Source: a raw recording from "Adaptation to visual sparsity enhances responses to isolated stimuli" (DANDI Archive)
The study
The authors image genetically targeted neurons of the motion-vision pathways in the optic lobe of living, head-fixed Drosophila shown light and dark patterns. They ask whether and how these neurons adapt to stimulus sparsity, that is, whether contrast changes are rare and isolated or dense.

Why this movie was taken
It is one recording of many, made to compare cell types of the ON (brightening) and OFF (darkening) pathways; it was not picked for what it shows and may be uneventful. Mi1 neurons, ON-pathway medulla cells, express jGCaMP7b (R19F01 driver; brighter = more calcium) in a female aged 2-7 days. One plane, 930 nm excitation. Top: fluorescence. Bottom: difference from each pixel's clip median (grey none, white brighter, black dimmer). First minute (0-59.69 s) of a 15 min recording; 195 frames, each averaging 4 raw frames, about 0.31 s apart at the stated 13 frames/s (the file also gives a conflicting 3). Stimulus identity and times, and scale, are not recorded. Smoothed and background-subtracted; alignment jumps undone in 47 raw frames. Remaining whole-image jumps are not neural activity, paired black and white edges may be motion, and speckle is photon noise. No bleaching correction.

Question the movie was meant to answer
Does Mi1 calcium change during the visual stimulation experiment, and if so where, when and in which direction?

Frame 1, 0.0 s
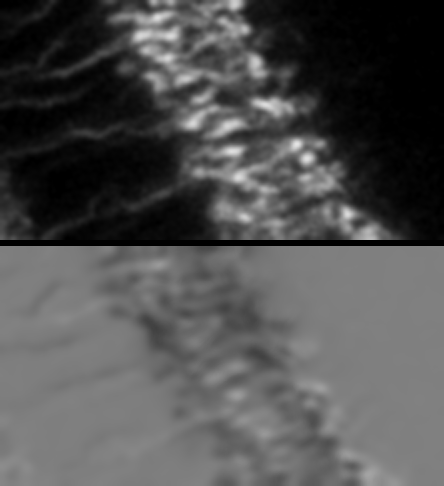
Mi1 neurons relay brightening signals through the fly's medulla, with about one cell per visual column. Other work shows that the lamina cell L1 releases glutamate in darkness, and that Mi1 needs the glutamate-gated chloride channel GluClα somewhere in the circuit to respond to light. Losing the channel only in cells postsynaptic to L1 spares their responses, and GABA acting through Rdl also contributes (PMC6845231). Brightening lifts this inhibition, so Mi1 depolarises and calcium enters its arbors. Mi1 branches in layers M1, M5 and M9-10, where its probably cholinergic terminals excite the direction-selective T4 cells (PMC5435463). The experiment asks whether these signals change when contrast changes are rare rather than dense.

Here thin, faint neurites run roughly in parallel, as columnar fibres should, into a dense band of bright varicosities where neighbouring cells' arbors meet. The band is probably the M9-10 output layer, since the label stops abruptly on its far side, but the frame does not settle the layer. Brightness differences between varicosities reflect jGCaMP7b amount and neurite thickness as well as calcium.

The whole layer sits about 20% below its clip median, most in the upper-middle columns, and the incoming neurites share the deficit. The arbors are almost in their usual place, so sideways displacement is too small to explain it. Low Mi1 calcium before the eye is driven, a different depth, or excitation still starting up could each do so, and one frame cannot separate them.

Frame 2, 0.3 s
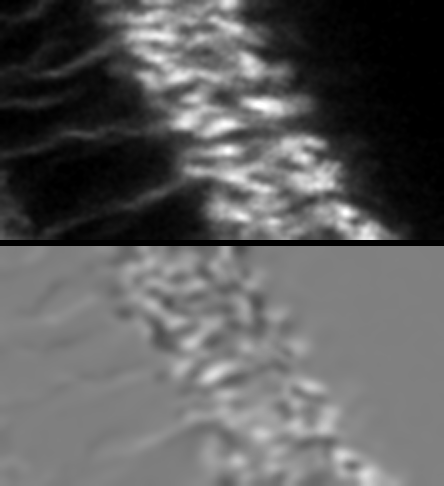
The Mi1 arbors have brightened strongly in all columns within a third of a second, from about 20% below their clip median to about 10% above it. The columns farthest along the band gained most and the uppermost least, and the incoming neurites lost much of their deficit too. The tissue shifted slightly toward the neurites, but movement within the plane cannot raise the light from the entire field as this did.

Calcium entering Mi1 could cause the rise: as the recording starts, light from the display, or the laser itself, may brighten the eye and relieve the inhibition of many Mi1 cells together. Another Mi1 fly, also filmed from the start of its recording, brightened between its first two frames as well. That would also happen, however, if excitation or detection were still coming up in the first frame. The stimulus at this moment is unknown.

The arbors are smeared, and two compact varicosities near the far edge lost their sharp outlines while the patch beside them filled in. Some branches may therefore lie at a different depth, which could add to the unevenness. Calcium is plausible, but the onset of recording makes it hard to call this first step a visual response.

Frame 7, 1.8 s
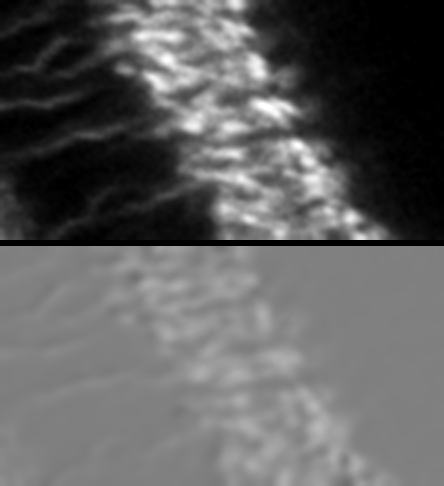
Mi1 fluorescence kept climbing for about another second, peaking near 18% above its clip median at 1.5 s and easing only slightly by 1.8 s. Every column shares the rise, but not evenly: the columns farthest along the band reached 20-25%, the uppermost ones little more than 10%. The incoming neurites climbed to about 7% above their median.

A rise that builds over a second and then begins to fade suits Mi1 responding to light at the start of the recording. In other work, Mi1 calcium jumps when a full-field light comes on, then decays to a plateau within 2 s (PMC6845231). Bleaching can only lower fluorescence, so it cannot make this climb, though it could help the later decline. Excitation that was still warming up is harder to exclude, and no stimulus time is recorded.

The arbors settled back into place and regained their usual pattern while staying bright, so the increase since 0.3 s was not mainly movement. Compact varicosities near the far edge returned by 0.6 s, which means their earlier loss of outline was movement or a passing change of depth.

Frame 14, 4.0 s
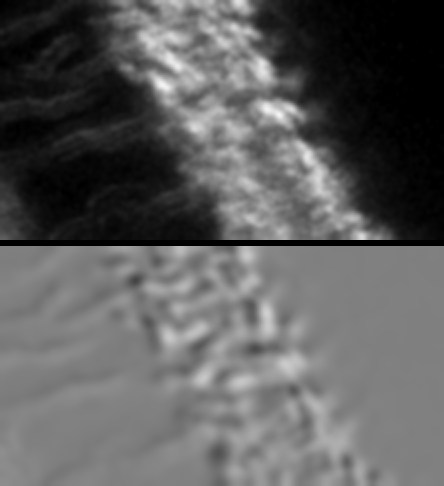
The early Mi1 excess is fading slowly and smoothly. Aligned to itself, the arbor layer fell from about 16% above its clip median at 1.8 s to 10% by 3.7 s, with all columns taking part and no group breaking away. Mi1 relaxing from its initial response to a sustained level would look like this, as would bleaching, and the two cannot be separated here. The fine paired edges that appeared at 3.4-3.7 s come from a slight shift and do not interrupt the decline.

At 4.0 s the arbors are blended from more than one position. Single incoming neurites appear as doubled, fainter strands, and varicosities blur together throughout the band. The doubled strands reveal only the part of the shift across the neurites, because a slide along their length would not split them. Blending lowers varicosity peaks, but the layer's total brightness has hardly changed, so calcium did not drop.

A muscle contraction or proboscis movement could tug the brain in a head-fixed fly, but behaviour was not recorded, and an alignment step would produce the same doubling.

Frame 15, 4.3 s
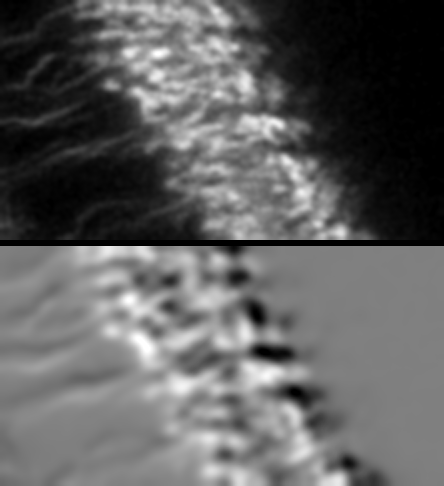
The Mi1 arbor layer has been displaced as a whole while its overall brightness stays above the clip median, slightly up on 4.0 s. Its edge facing the incoming neurites lies above the median and its far edge well below, with the two running side by side past many columns. Calcium falling in the far arbors while rising in the near ones could give two opposite rims, but the bright varicosity cluster at the far edge and its neighbours shifted together toward the neurites, and the neurites carry paired edges too. Tissue displacement explains the rims.

The neurites are single strands again, so this interval was probably spent mostly near one displaced position, whereas 4.0 s mixed several. The step runs along the neurites and also across them, and covers roughly a sixth of the layer's thickness.

The arbors keep the same arrangement in the new place, so Mi1 brightness can still be followed by moving with them: no column has dropped, and the middle columns are somewhat brighter. A muscle-driven tug remains a guess, and a leftover alignment step is at least as plausible.

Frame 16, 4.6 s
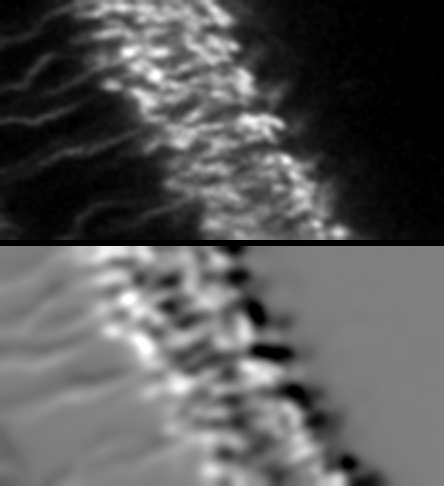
Mi1 fluorescence has fallen abruptly in all columns while the arbors hold their displaced position. Followed with the displaced arbors, the layer dropped by about 17 points in one step, from well above its clip median to slightly below it, and the incoming neurites dimmed as well. The light from the entire field fell equally, so this is not a product of the move. Another Mi1 fly, filmed from the start of its own recording, dimmed at the same moment, which points to the stimulus rather than to this fly's movement.

A sudden darkening of the whole scene would do it: L1 would release more glutamate, inhibition would close on many Mi1 cells together, and calcium would be cleared. The direction of the light change is inferred, since no stimulus is recorded.

The bright varicosity clusters along the far edge stay where they were at 4.3 s, and the fainter copies beyond them have largely gone, so nearly all averaged raw frames now share one position. That loss deepens the dark far rim and is not a local calcium change. The arbors keep their arrangement, so the shift is nearly rigid and depth has changed little; sustained muscle tension or a leftover alignment jump could hold it.

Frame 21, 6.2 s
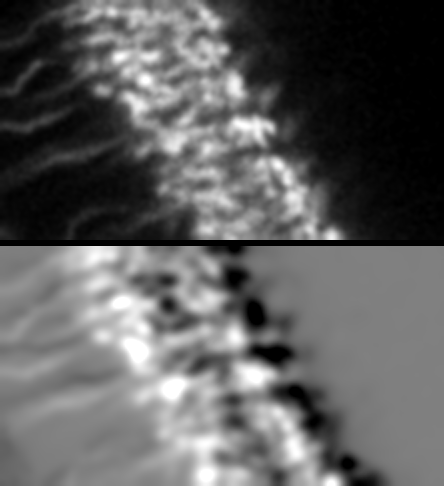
Mi1 calcium probably fell to a low at 4.9 s and then rose strongly across the whole layer. Followed with the displaced arbors, the layer was about 14% below its clip median at 4.9 s, rose to 9% above by 5.5 s and reached 15% above by 6.2 s. The incoming neurites went through the same swing. All columns moved together, with no place where the change started.

A bright phase relieving inhibition of many Mi1 cells at once would give this shared rise, following the darkening suspected at 4.6 s. Another Mi1 fly at the same point in its recording also climbed from a low to a peak at 6.2 s, so a common visual stimulus is more likely than chance movement, bleaching or a private change of depth. The actual stimulus is not recorded.

The arbors drifted further toward the neurites by 6.2 s, and one far-edge varicosity became more compact, so a small depth change may modify single varicosities. It does not explain a rise shared by neurites and every column. The dark far rim still reflects displacement.

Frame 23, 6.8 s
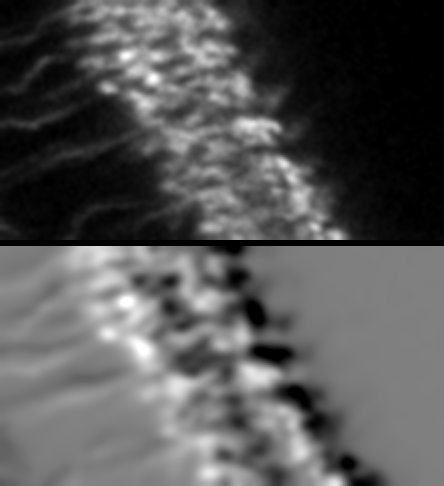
Mi1 calcium has probably fallen again across the layer. Followed with the displaced arbors, brightness dropped from about 15% above the clip median at 6.2 s to 3% at 6.5 s and 7% below by 6.8 s. The incoming neurites dimmed with it. Another Mi1 fly at the same time in its recording dimmed in step, so a shared darkening of the scene, which would renew inhibition of many Mi1 cells, is the simplest cause. That the scene darkened remains an inference.

The drop of more than 20 points within 0.6 s shows that calcium leaves these arbors, and jGCaMP7b reports it, quickly enough to follow changes on this time scale.

Some detail does suggest a slightly different depth: two compact varicosities on the neurite side stay bright, the compact far-edge one spreads into a softer patch, and one curved neurite is easier to trace. Depth can account for such local differences but not easily for a fall shared by all columns. The arbors have moved part of the way back from the incoming neurites, yet the persistent dark far rim shows that they are still displaced.

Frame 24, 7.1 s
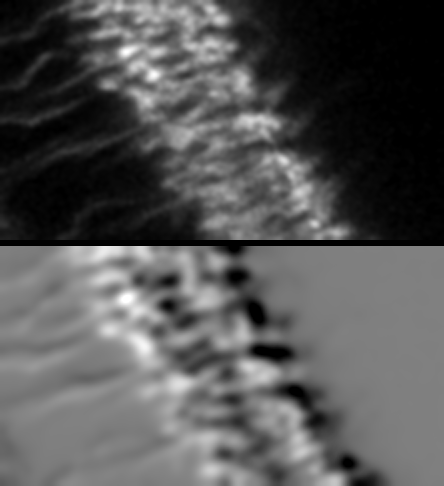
Mi1 fluorescence has fallen a little further, to about 12% below its clip median, much the same low as at 4.9 s. The decline is shared by the arbor columns and the incoming neurites, and another Mi1 fly was falling at the same moment. Continued darkness, holding many Mi1 cells under inhibition, would fit, though the light level is not recorded. The high near 6.2 s and the two lows, about two seconds apart, begin to look like a repeating stimulus.

The arbors remain displaced. Neurites, the two compact varicosities on the neurite side and the far-edge cluster all shifted slightly back together, so the tissue moved as one.

Inside the band, rounded varicosities have given way to slanting streaks roughly parallel to the incoming neurites. Movement along the columns during averaging could smear varicosities while leaving the neurites thin and single, as they are here; a small depth change is also possible. It would fit the smooth, roughly triangular patch replacing mottled varicosities where a neurite enters midway along the band. Blur explains these local differences but does not remove light from the entire field.

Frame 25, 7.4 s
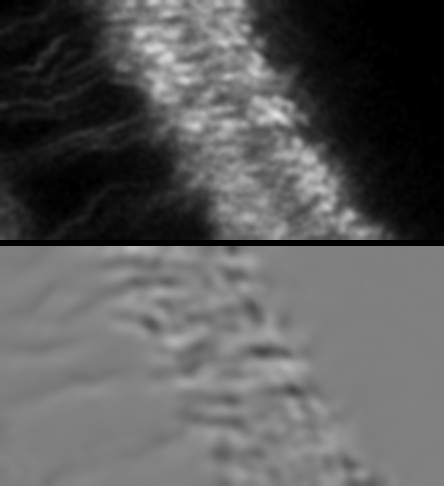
Mi1 fluorescence is rising again across the layer, by about 14 points in one step to slightly above its clip median, even though this frame is blurred. Blur alone spreads light without adding any, so the gain points to calcium returning to many Mi1 cells together, about two seconds after the previous recovery began. Another bright phase of a repeating stimulus would explain it, but no stimulus times are recorded.

The arbor layer has also moved back to its usual position, taking the apparent near-side gain and far-edge loss with it. Varicosities along both edges shifted together, away from the incoming neurites, and the dark far rim nearly vanished. Terminals losing and regaining calcium would not carry the whole layer with them, so the opposite rims came from displacement. A return within about 0.3 s could be sudden muscle relaxation or a leftover alignment step.

Several neurites are faint and doubled, so the averaged raw frames probably still include more than one position. The smooth triangular patch has given way to mottled varicosities, which suggests movement or a passing depth change rather than a thicker Mi1 branch.

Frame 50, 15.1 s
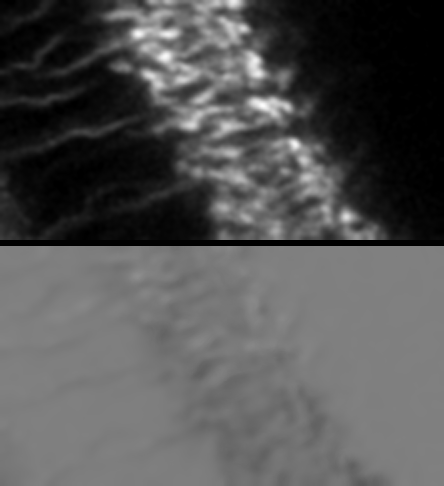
Mi1 calcium is rising and falling in a regular rhythm of about 2.0 s, in every column at once. With the arbors back in place, the layer peaked 6-12% above its clip median at 8.3, 10.2, 12.3 and 14.2 s and sank to 10-12% below it at 8.9, 11.1, 12.9-13.2 and 15.1 s, continuing the swings at 4.3-7.4 s. Each high phase lasts a little over a second and climbs slightly toward its end; each fall takes 0.3-0.6 s. Columns farthest along the band swing most, about three times as much as the uppermost, but all within about a tenth of a second of one another.

A full-field light alternating with darkness would do this: each brightening relieves inhibition of many Mi1 cells together, and each darkening restores it. That remains an inference, but another Mi1 fly, filmed from the start of its recording, shows the same rhythm with falls at nearly the same times. Mi1 in other work also rises to full-field light and returns at its offset (PMC13211874).

The varicosities keep their shapes through these swings, the neurites follow them, and the tissue outside the label does not. Movement and bleaching cannot produce the rhythm, and a laser fluctuation would not vary among columns. Successive peaks shrink from about 12% to 6%, which could be adaptation or bleaching.

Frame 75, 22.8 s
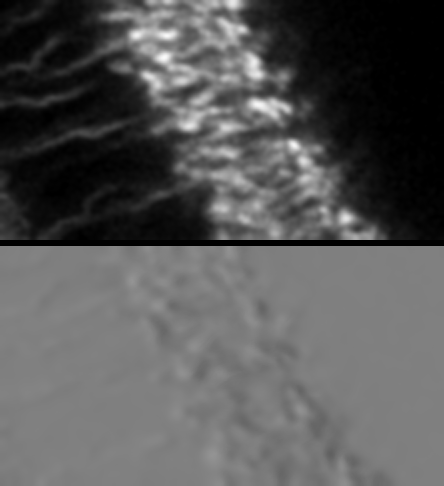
Mi1 calcium completed one more full swing and then the rhythm stopped. The layer rose to about 7% above its clip median at 16.3 s and fell to 10% below by 17.2 s. By 17.8 s it had recovered to near its median and stayed there instead of beginning another high phase. Another Mi1 fly stopped at the same time, so a flashing stimulus probably ended, perhaps replaced by a steady intermediate light or a patterned scene; neither is recorded.

The 17.2 s fall was strong, near 18%, in the columns farthest along the band and almost absent in the uppermost ones. Those columns may view a part of space the stimulus reached weakly, or the plane may cross fewer of their responsive branches.

From 18 to 22 s the layer stayed within about 2% of its median, which shows how little Mi1 fluctuates when not driven rhythmically. The columns around the prominent far-edge cluster lay slightly low at times from 19.4 s. By 22.8 s the columns beyond the middle had slipped 6-11% below their median while the uppermost had hardly changed. A slight shift toward the neurites adds light near-side and dark far-side edges, but this local dimming persists when the arbors are aligned. Local darkening or inhibition from the surround could cause it.

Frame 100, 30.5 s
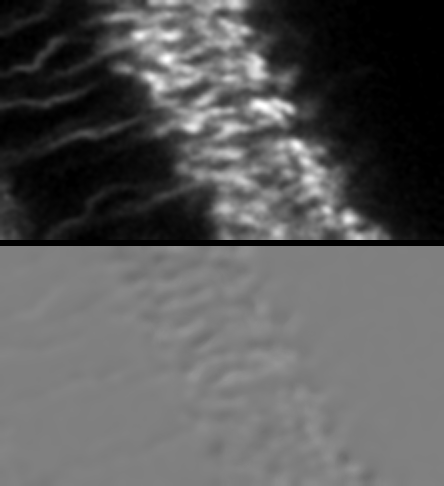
Mi1 calcium probably fell in a small group of neighbouring columns, the clearest local response so far. From 23.1 to 25.2 s one strip, tilted like the columns, lay about 10-15% low across the arbor layer, from varicosities on the neurite side to the prominent far-edge cluster. Columns toward the uppermost neurites stayed at or above their median, while those farther along were low at 23.1 s and then only 3-6% low. The strip recovered by about 26.5 s. Varicosities kept their shapes and places, so displacement is unlikely, and neither bleaching nor a laser fluctuation would pick out one strip.

Local darkening could do this by renewing L1's inhibition of those columns; light in the cells' inhibitory surround could too. Another Mi1 fly also had one group of columns low over the same seconds, which favours a patterned stimulus.

From 26.8 to 29.2 s the whole layer sat 3-5% above its median. Within that rise, calcium may have swept along the layer: the upper and middle columns brightened at 27.7 s, then those farthest along at 28.0 s as the uppermost slipped back. The step is weak, but a bright edge crossing the eye could release neighbouring Mi1 cells in turn. By 30.5 s the layer was near its median again, with only fine paired edges from slight movement.

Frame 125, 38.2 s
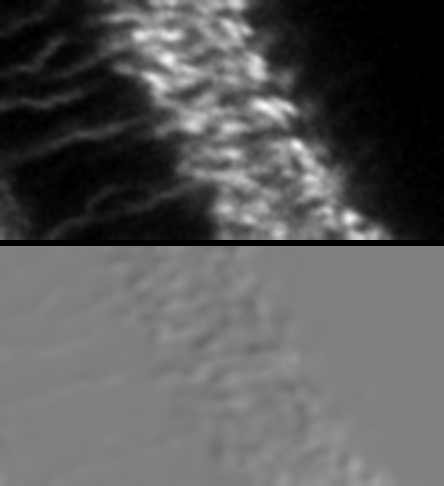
Mi1 calcium probably declined slowly across the layer and then recovered, most strongly in the middle and upper-middle columns. The layer drifted from its clip median at about 31 s to roughly 7% below it at 35.4 s. Columns farthest along the band led, several percent low from about 32.6 s. The columns from the middle toward the uppermost neurites followed, reaching 10-14% below at 35.1-36.6 s, including the prominent far-edge cluster at 35.4 s. A few columns just beyond the middle were back at their median by 35.7 s while their neighbours stayed low, so this is not one uniform dimming.

Most columns recovered by 37.2 s and the layer was close to its median at 38.2 s, a faint excess just appearing farthest along the band. Another Mi1 fly followed a similar fall and recovery over the same seconds, so a visual stimulus darkening different columns in turn, through renewed inhibition of Mi1, is more likely than bleaching or movement. What was shown is unknown.

The arbors shifted slightly at 34.5 s, and paired light and dark edges remain at 35.7 s. They blur the boundaries of the low region, but the fall is still there when the arbors are aligned.

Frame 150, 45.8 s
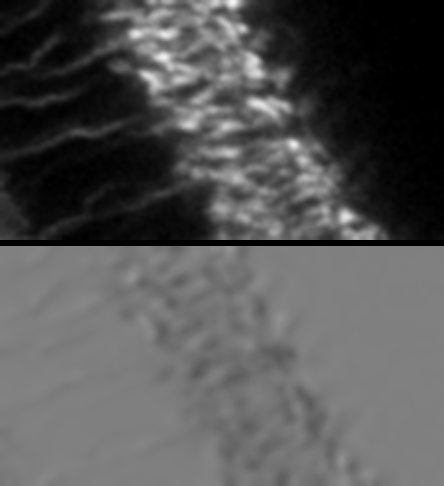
Mi1 calcium rose briefly in sequence along the layer, stayed modestly raised, and then fell slowly across all columns. The columns farthest along the band brightened by 5-7% at 38.5 s, the middle ones and their farther neighbours by 7-11% at 38.8 s, and those toward the uppermost neurites by up to 7% at 39.1 s, when the farthest had already slipped back. Medulla columns map visual space, so a bright edge crossing the eye could relieve inhibition of neighbouring Mi1 cells in turn. The sequence is weak and three frames long, but another Mi1 fly also shows a brief, staggered rise at this point.

Most of the layer then stayed about 4-5% above its clip median until about 40.3 s and returned to it near 41.5 s. At 41.8 s paired edges show slight displacement. Over the next four seconds brightness declined to about 12% below the median at 45.8 s, in nearly every column; the prominent far-edge cluster lost about 16% while keeping its shape.

Renewed inhibition of many Mi1 cells, as a scene darkens gradually, could cause this shared fall. A slight shift toward the neurites accounts for part of the far rim only. The neurites dimmed by about 10% as well, so calcium may have fallen throughout the cells. The other fly dimmed over the same seconds, which makes a private change in depth or bleaching less likely.

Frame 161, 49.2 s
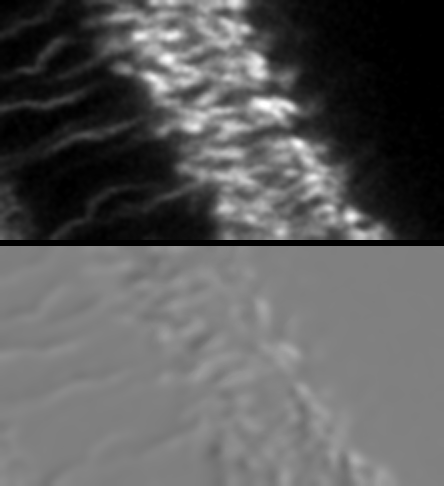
Mi1 calcium probably recovered from its low as a wave that crossed the whole layer in about 0.6 s. The band was still about 9% below its clip median at 46.5 s. The columns at the far end began to brighten at 46.8 s, and by 47.1 s those farthest along the band lay 6-10% above the median while the uppermost remained low. At 47.4 s the middle columns, including the prominent far-edge cluster, were 10-13% up. At 47.7 s the uppermost third was brightest, and the middle and far columns had slipped back. Each group of columns stayed bright for only one or two frames, and the varicosities kept their shapes.

Because medulla columns map visual space, a bright edge or bar crossing the eye could release neighbouring Mi1 cells from inhibition in turn. The stimulus is not recorded, but a uniform excitation change, bleaching or a rigid shift cannot travel through successive columns. Another Mi1 fly also brightened briefly at this moment.

From 48.3 to 49.2 s nearly the whole layer stayed about 3-5% above its median, with the incoming neurites sharing it at 48.9 s. By 49.2 s the arbors have shifted slightly away from the neurites, giving a light far rim, and the curved neurite is clearer; the modest excess remains when the arbors are aligned.

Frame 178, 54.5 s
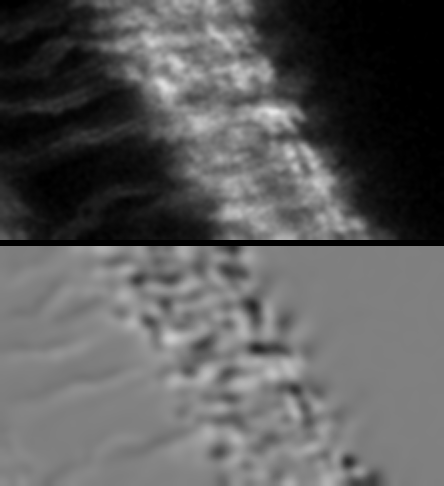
Mi1 calcium may have dipped briefly in the columns toward the uppermost neurites, but by 54.5 s movement hides any response. At 50.2 s those columns lay below their clip median while columns farther along showed mostly mixed differences. A weaker deficit remained at 51.1 s, when the varicosities were sharp again, and most had recovered by 51.7 s. Local L1 inhibition could do this, as suggested for 35.7 s, but softened varicosities and light far-rim edges at 50.2 s make displacement or defocus a serious alternative. From 51.7 to 53.5 s the layer stayed near its median, with no column standing apart.

At 54.5 s varicosities smear together and neurites become faint and doubled, much as at 4.0 s. The prominent far-edge cluster has a dark side and a light side, showing a shift mainly across columns. Blending several positions explains its lower peaks without calcium falling. The recurrence fits intermittent muscle tugs, though imperfect alignment remains possible.

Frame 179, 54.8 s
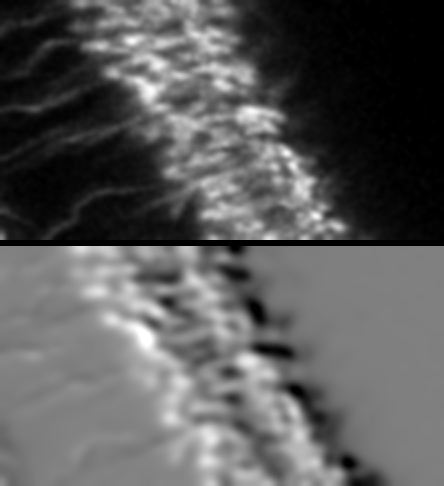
The Mi1 arbor layer has been carried toward the incoming neurites, and this step shows no calcium response that can be separated from the move. Compact varicosities on the neurite side, the prominent far-edge cluster and the far-edge chain beyond it all shifted together, leaving a light near rim and a dark far rim. The neurites stay nearly in line because the shift runs mostly along their length.

The arbors sharpened as they moved, so this average probably holds mostly one position, whereas 54.5 s blended several. That alone can raise varicosity peaks, so the excess over the clip median inside the band is not good evidence of a calcium rise.

Blur followed by a sharp, displaced layer repeats the order seen from 4.0 to 4.6 s, which fits a recurring muscle tug, though an alignment step remains possible. A forked process is now clear where a neurite enters the layer, so slightly different Mi1 branches may also have come into the plane.

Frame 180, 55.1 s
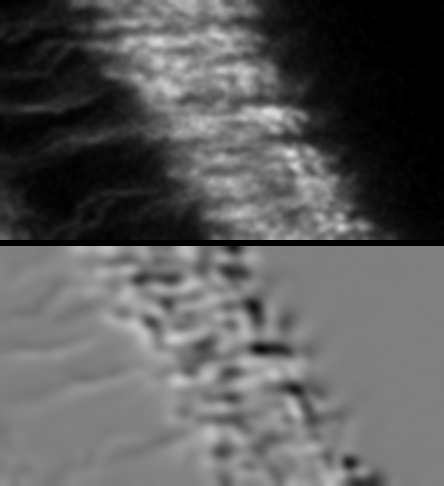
The Mi1 arbor layer has moved most of the way back from the incoming neurites, and the apparent near-side gain has largely gone with it. The prominent far-edge cluster and the far-edge chain shifted outward together, so the light rim and much of the excess inside the band at 54.8 s came from displacement and sharpening, not from calcium entering Mi1 terminals.

Varicosities are drawn out along the columns, the far-edge cluster trails fainter fingers outward, and one curved neurite looks doubled. This average therefore probably blends positions as the tissue returned, which lowers peaks without calcium falling. Remaining dark patches on the far rim and mixed differences within the band fit an incomplete return.

The earlier displacement lasted about three seconds, but this one began to reverse within about 0.3 s. A brief muscle twitch could do that, as could an alignment step. The forked process has faded into blur, so a depth change remains unsettled.

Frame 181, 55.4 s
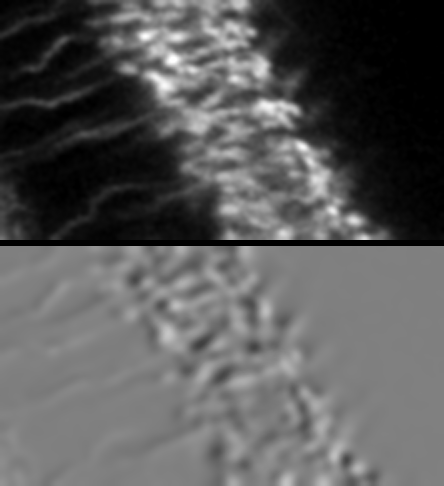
The Mi1 arbor layer has settled close to its usual place, with no calcium response that stands apart from the movement. Varicosities smeared along the columns at 55.1 s are compact again, and the curved neurite that looked doubled is one strand, so this average holds mostly a single position.

The layer tightened from both sides: its near edge drew back from the neurites while the far-edge cluster ended slightly nearer to them. That fits loss of blur better than one simple shift. Brighter varicosity peaks are expected from it without calcium entry, and the dark far rim has broken into fine mixed differences with no whole column up or down.

The outward fingers on the far-edge cluster remain in this sharp view, so they are probably real terminal branches, not the blur I suggested at 55.1 s. The whole excursion lasted about a second, which fits a brief muscle twitch, though an alignment fault remains possible. Slight depth differences may persist.

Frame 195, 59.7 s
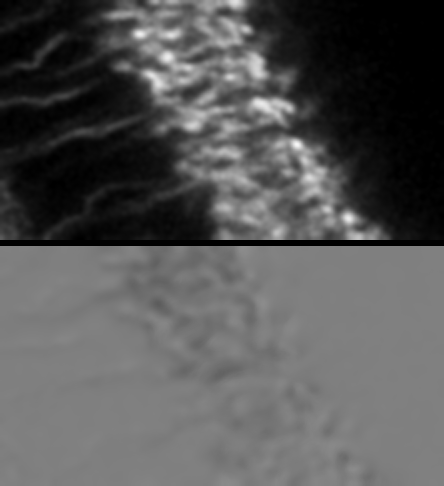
Mi1 calcium probably swept along the layer once more soon after the arbors settled, this time from the uppermost columns toward the farthest ones. At 55.7 s the uppermost third lay up to 10% above its clip median while the far columns were about 8% below. At 56.0 s the middle columns, including the prominent far-edge cluster, rose 12-16%. At 56.3 s the columns farthest along the band reached 8-13% above, and the upper ones had slipped back. The order is opposite to the wave at 47.1-47.7 s, as if an edge had crossed the eye the other way and released Mi1 columns in turn. The arbors were still slightly displaced, but their position barely changed over these frames, so a shift does not explain a travelling rise. Another Mi1 fly also brightened briefly near this time, though its image was less stable.

The fine paired edges faded gradually from 55.4 to 58.2 s as the tissue crept back, and the cluster's fingers persisted throughout, supporting real terminal branches. Elastic relaxation after a muscle tug is a plausible cause.

From 58.5 s Mi1 calcium probably dipped again, most in the columns toward the uppermost neurites, which reached about 9-14% below by 59.7 s while the others were 3-9% low. This unevenness fits neither uniform bleaching nor a laser dip. Local inhibition of Mi1 could do it, as could a slight tilt in depth; the faintly dimmed neurites leave depth open.

